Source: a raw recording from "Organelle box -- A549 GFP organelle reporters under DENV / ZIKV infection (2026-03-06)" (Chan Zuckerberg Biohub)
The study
Live human A549 lung adenocarcinoma cells, each well carrying one GFP-tagged organelle marker (MAP4, TOMM70, VPS35, ATG101, ATP1B3 or PEX3), are imaged in 3D every 6 hours on a spinning-disk confocal in two uninfected wells, a Dengue-virus well and a Zika-virus well.

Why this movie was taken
It is one field of the Zika well (D4) in a collection pairing organelle reporters with label-free images across infection conditions; nobody chose it for what it shows. Left: GFP-tagged ATG101, a marker for autophagosome formation sites, as a maximum projection that may not span the cells' whole depth (gamma 0.7, fixed contrast; the brightest parts can saturate). Right: label-free phase reconstructed from brightfield, one plane. Four frames, at 0, 6, 12 and 18 h after the first; filming began a few hours after virus was added (exact time and dose not given). 0.353 µm per pixel. No channel reports which cells are infected, and cells can move, divide or detach unseen between frames. No correction for bleaching, drift or focus. Other fields of this well are not independent replicates; uninfected and Dengue fields exist for comparison.

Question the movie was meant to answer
Do the amount and distribution of ATG101-GFP signal, and the cells' shape, number and appearance in phase, change over 18 h in the Zika-exposed well, and if so, how?

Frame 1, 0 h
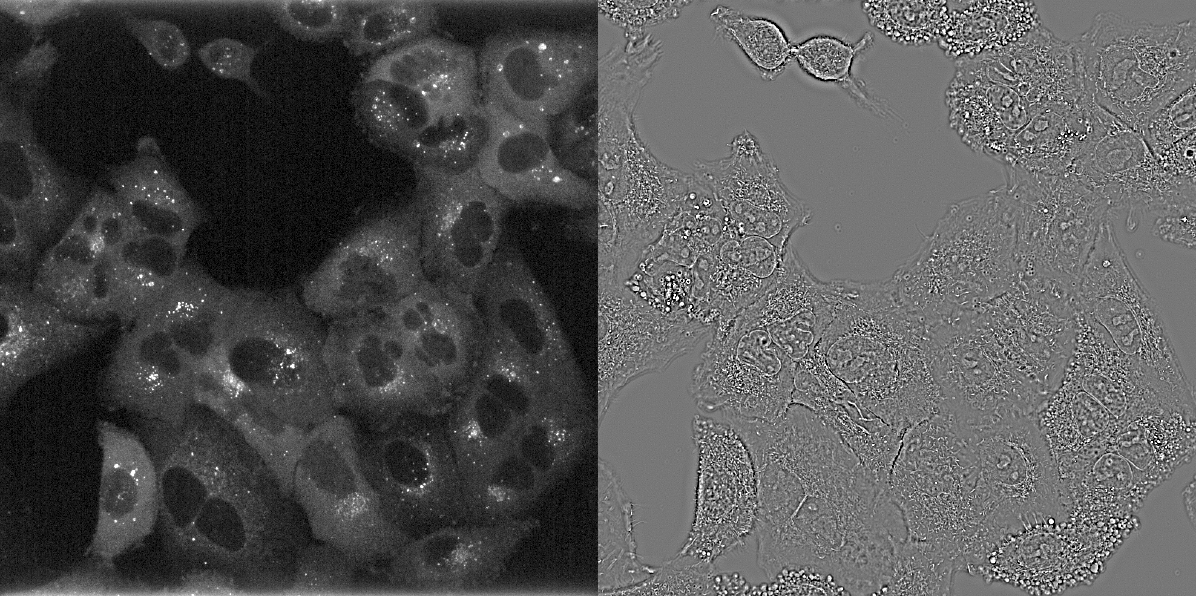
These A549 lung epithelial cells carry GFP on ATG101, a subunit of the ULK1 complex (with ULK1, ATG13 and FIP200), which starts autophagosomes. In other cells, ATG101 stabilises ATG13. When nutrient signalling through mTORC1 falls, the complex gathers at ER-associated sites where a phagophore will grow, and it leaves as the membrane matures. Diffuse signal therefore reports the reserve pool, and puncta report probable initiation sites. Zika replicates on remodelled ER and in other cell types has been reported to stimulate autophagy while blocking ER-phagy, so the experiment probes whether recruitment shifts as infection proceeds.

At present most ATG101 is a cytosolic pool largely excluded from nuclei, while most cells also hold puncta, often clustered beside the nucleus. This could be basal autophagy or an early response. Some clusters may instead be lysosomal autofluorescence or tagged-protein aggregates, since no second marker is present. Cells differ widely in puncta and cytosolic level, and several have multiple or lobed nuclei, none of which identifies infection.

The cells are mostly spread in a joined sheet with open gaps, some coarsely granular in phase. Two small cells joined by a narrow bridge are probably recent daughters, so the culture appears viable and still dividing, without widespread rounding.

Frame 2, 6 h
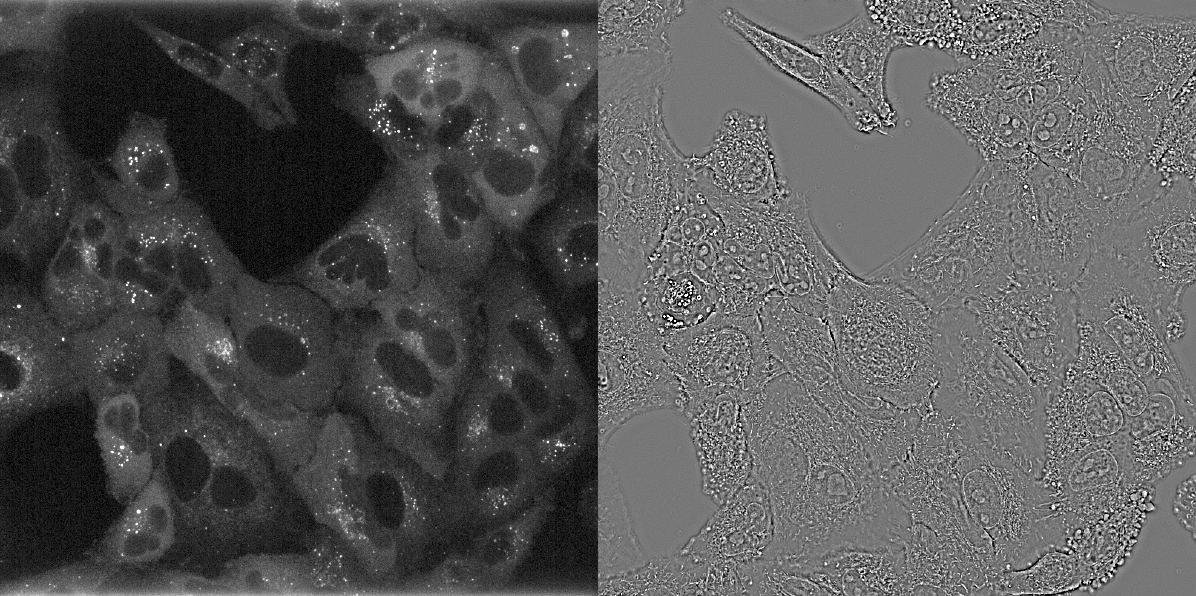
The ATG101 pool is redistributing cell by cell rather than shifting across the sheet. The large single-nucleus cell in the middle of the sheet has lost most of its dense juxtanuclear cluster and keeps only sparse, smaller puncta, while its elongated neighbour still holds a compact cluster. ULK1-complex sites usually last minutes in other cells, so a cluster seen at both times is either constantly renewed or made of longer-lived lysosomes or aggregates; six-hour sampling cannot say which. Cytosolic ATG101 stays broadly similar and nuclei remain largely excluded, so nothing here points to a uniform Zika response.

The culture is still growing. The bridged pair has flattened and elongated side by side, supporting the reading that they are daughters re-spreading after division. Where one bright, crescent-shaped cell bordered the lower gap, two similarly bright cells now sit, probably its daughters, though the division itself was not seen. Some cells remain coarsely granular, but there is no widespread rounding or loss.

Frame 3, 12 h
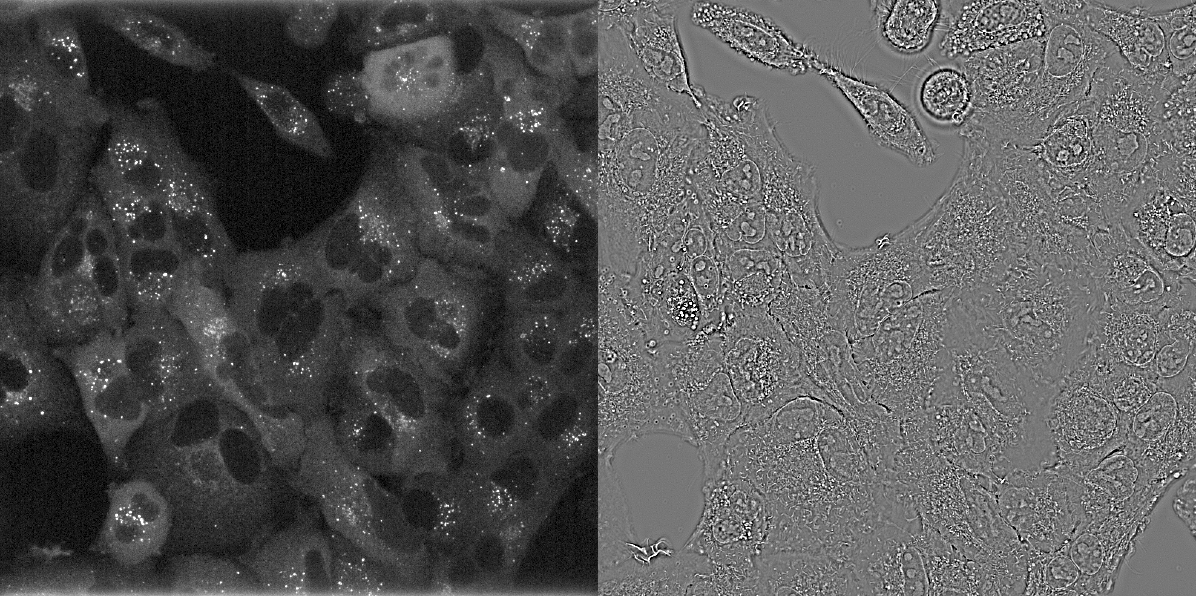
ATG101 puncta are now more prominent across many cells, suggesting more initiation sites or longer-lived ones, although lysosomes or aggregates could contribute. Bright puncta rise from about 10 to 13 per 1,000 µm² of cell since 6 h, and their width is unchanged, so sharper focus is an unlikely cause. The rise is uneven: the elongated cell's compact cluster has loosened even as its neighbours gain puncta. Cytosolic ATG101 persists in most cells, so the reserve pool is not visibly exhausted.

The large cell with one smooth nucleus has probably divided. Two nuclei now lie where it was, and in phase a cell border runs between them, so the apparent lobed nucleus belongs to two adjoining cells. Each carries its own puncta on the side away from the border, as expected if sisters rebuild their juxtanuclear membranes after mitosis. The division itself fell between frames.

The bridged pair has become two spindle-shaped cells touching only at their tips, and neighbouring cells have spread into part of the upper gap. Two rounded cells now sit at that gap, trailing retraction fibres. They could be dividing or detaching; Zika injury cannot be inferred.

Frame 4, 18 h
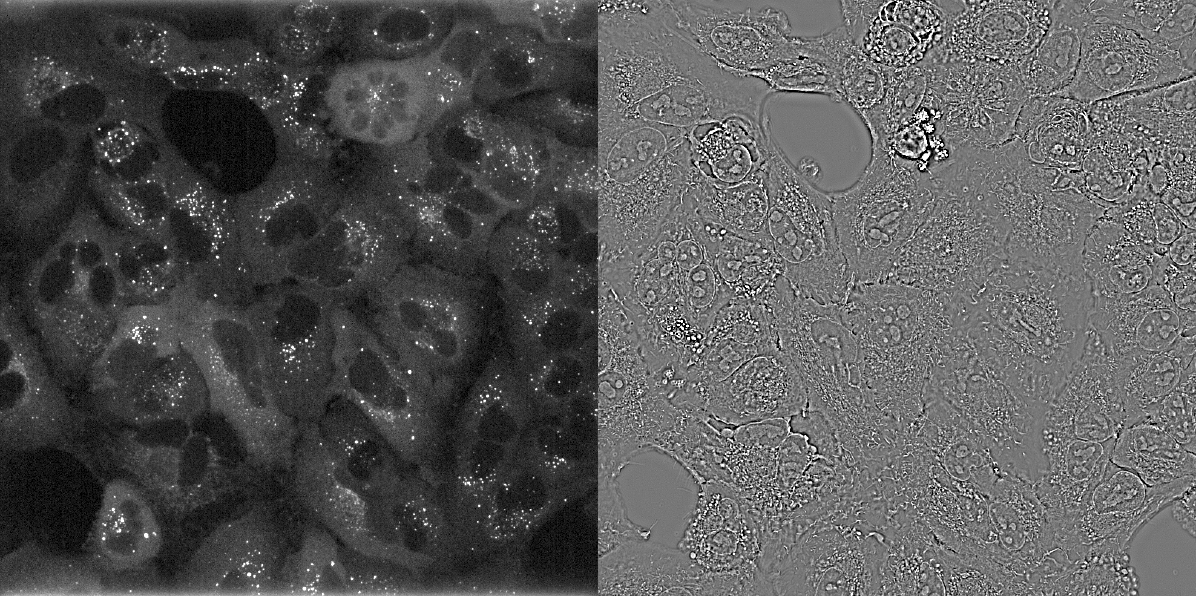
ATG101 recruitment is still rising as the sheet closes. Puncta increase from about 32 to 35 per 1,000 µm² of cell since 12 h, a modest step, and the bright ones from about 13 to 15, over a cytosolic pool that persists. The puncta remain patchy, so cells probably differ in how much initiation they sustain, though slower clearance or lysosomal signal would look the same.

In the bright multinucleate cell, puncta sit at the centre of a rosette of nuclei or nuclear lobes, probably where microtubules converge and gather membranes, including lysosomes. Of the two adjoining cells that replaced the large central cell, one nucleus now has puncta below it and another, nearer the gap, has puncta above, as expected for sisters moving apart, though lineage is uncertain.

Neighbouring cells have spread across most of the upper gap, and the former spindle-shaped pair appears flattened into its margin. A refractile, blebbed body near that gap suggests isolated cell death, possibly of a rounded cell seen earlier. Another compact cell is bordered by clear crescents, as if partly enclosed by its neighbour, and its puncta ring a granular zone beside its nucleus. It may be rounding or engulfed. Most cells remain spread. Similar isolated refractile bodies occur in uninfected fields, so this one is not evidence of Zika injury.

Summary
ATG101 belongs to the ULK1 complex, which in other cells gathers at ER-associated sites to start autophagosomes. Its cytosolic signal therefore reports a reserve pool, and its puncta report probable initiation sites, although lysosomes or aggregates could contribute. At 0 h most cells already had both, with puncta often beside the nucleus. By 6 h the large central cell had lost its dense cluster while its elongated neighbour kept one. From 6 h onward puncta rose across the field, unevenly from cell to cell, and bright ones were nearly twice as dense at 18 h as at 0 h. The cytosolic pool persisted.

The culture kept growing. The bridged pair, probably daughters, re-spread by 6 h. The large central cell had probably divided by 12 h, when a cell border separated two nuclei in its place. Neighbouring cells shrank the upper gap from about 6,800 to 1,000 µm² by 18 h. One blebbed body at 18 h suggests isolated death.

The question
Partly answered. Puncta went from about 30 per 1,000 µm² of cell at 0 h to 28, 32 and 35 at 6, 12 and 18 h, and bright puncta from 8 to 15, while punctum width stayed constant. They also became more scattered in some cells. Median cell signal fell about 12%, but uninfected fields also fell, so this is not evidence that Zika depletes the pool. In phase, the sheet became more crowded as cells spread and probably divided. Rounded cells at 12 h and one probable dying cell at 18 h do not amount to widespread cytopathic damage.

Three uninfected fields from two wells became more crowded without a rise in puncta density, which fell by 11–22%, though bright puncta rose by about a quarter in one of them. A second field of this Zika well and one dengue field rose by 13–15%. Crowding alone is therefore a weaker explanation, and the difference fits a response to infection. It remains suggestive: there is one Zika well, infected cells are unmarked, and more puncta can mean more initiation or slower clearance.

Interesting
1. One multinucleate cell, already about twice as bright as the field at 0 h, is brightest when compact at 12 h, returns to its starting level by 18 h, and arranges its nuclei or lobes around central puncta. Clustered centrosomes might organise both. Zika raises the number of centriolar foci in HeLa, RPE-1 and microglial cells, though not in the ReN neural progenitors tested alongside (PMC5303270), but this cell already had a lobed or multiple nucleus at 0 h. The arrangement is clear, its cause uncertain. Centrosome, microtubule and viral-envelope staining, compared with uninfected cells, would test it.

2. Coarsely granular cells, conspicuous at 0 h, look less common by 18 h. They may be consuming lipid droplets: in Huh7 cells Zika triggers lipophagy by activating ULK1 through AMPK (PMC9667116). They may also simply flatten or leave focus, and uninfected fields contain such cells too. Low confidence. A lipid-droplet dye with z-stacks and autophagy inhibition would test this.

3. A compact cell at 18 h seems partly enclosed by a neighbour, and its puncta ring a granular zone beside its nucleus. It may be engulfed alive (entosis), dying or just rounding. The ring could instead outline the compact, often toroidal juxtanuclear ER mass that Zika builds in SNB19 astrocytoma cells by 24 h (PMC8699624). Low confidence. Membrane labelling, LC3 and LAMP1 imaging every few minutes, with ROCK inhibition to block entosis, and double-stranded RNA staining would separate these.

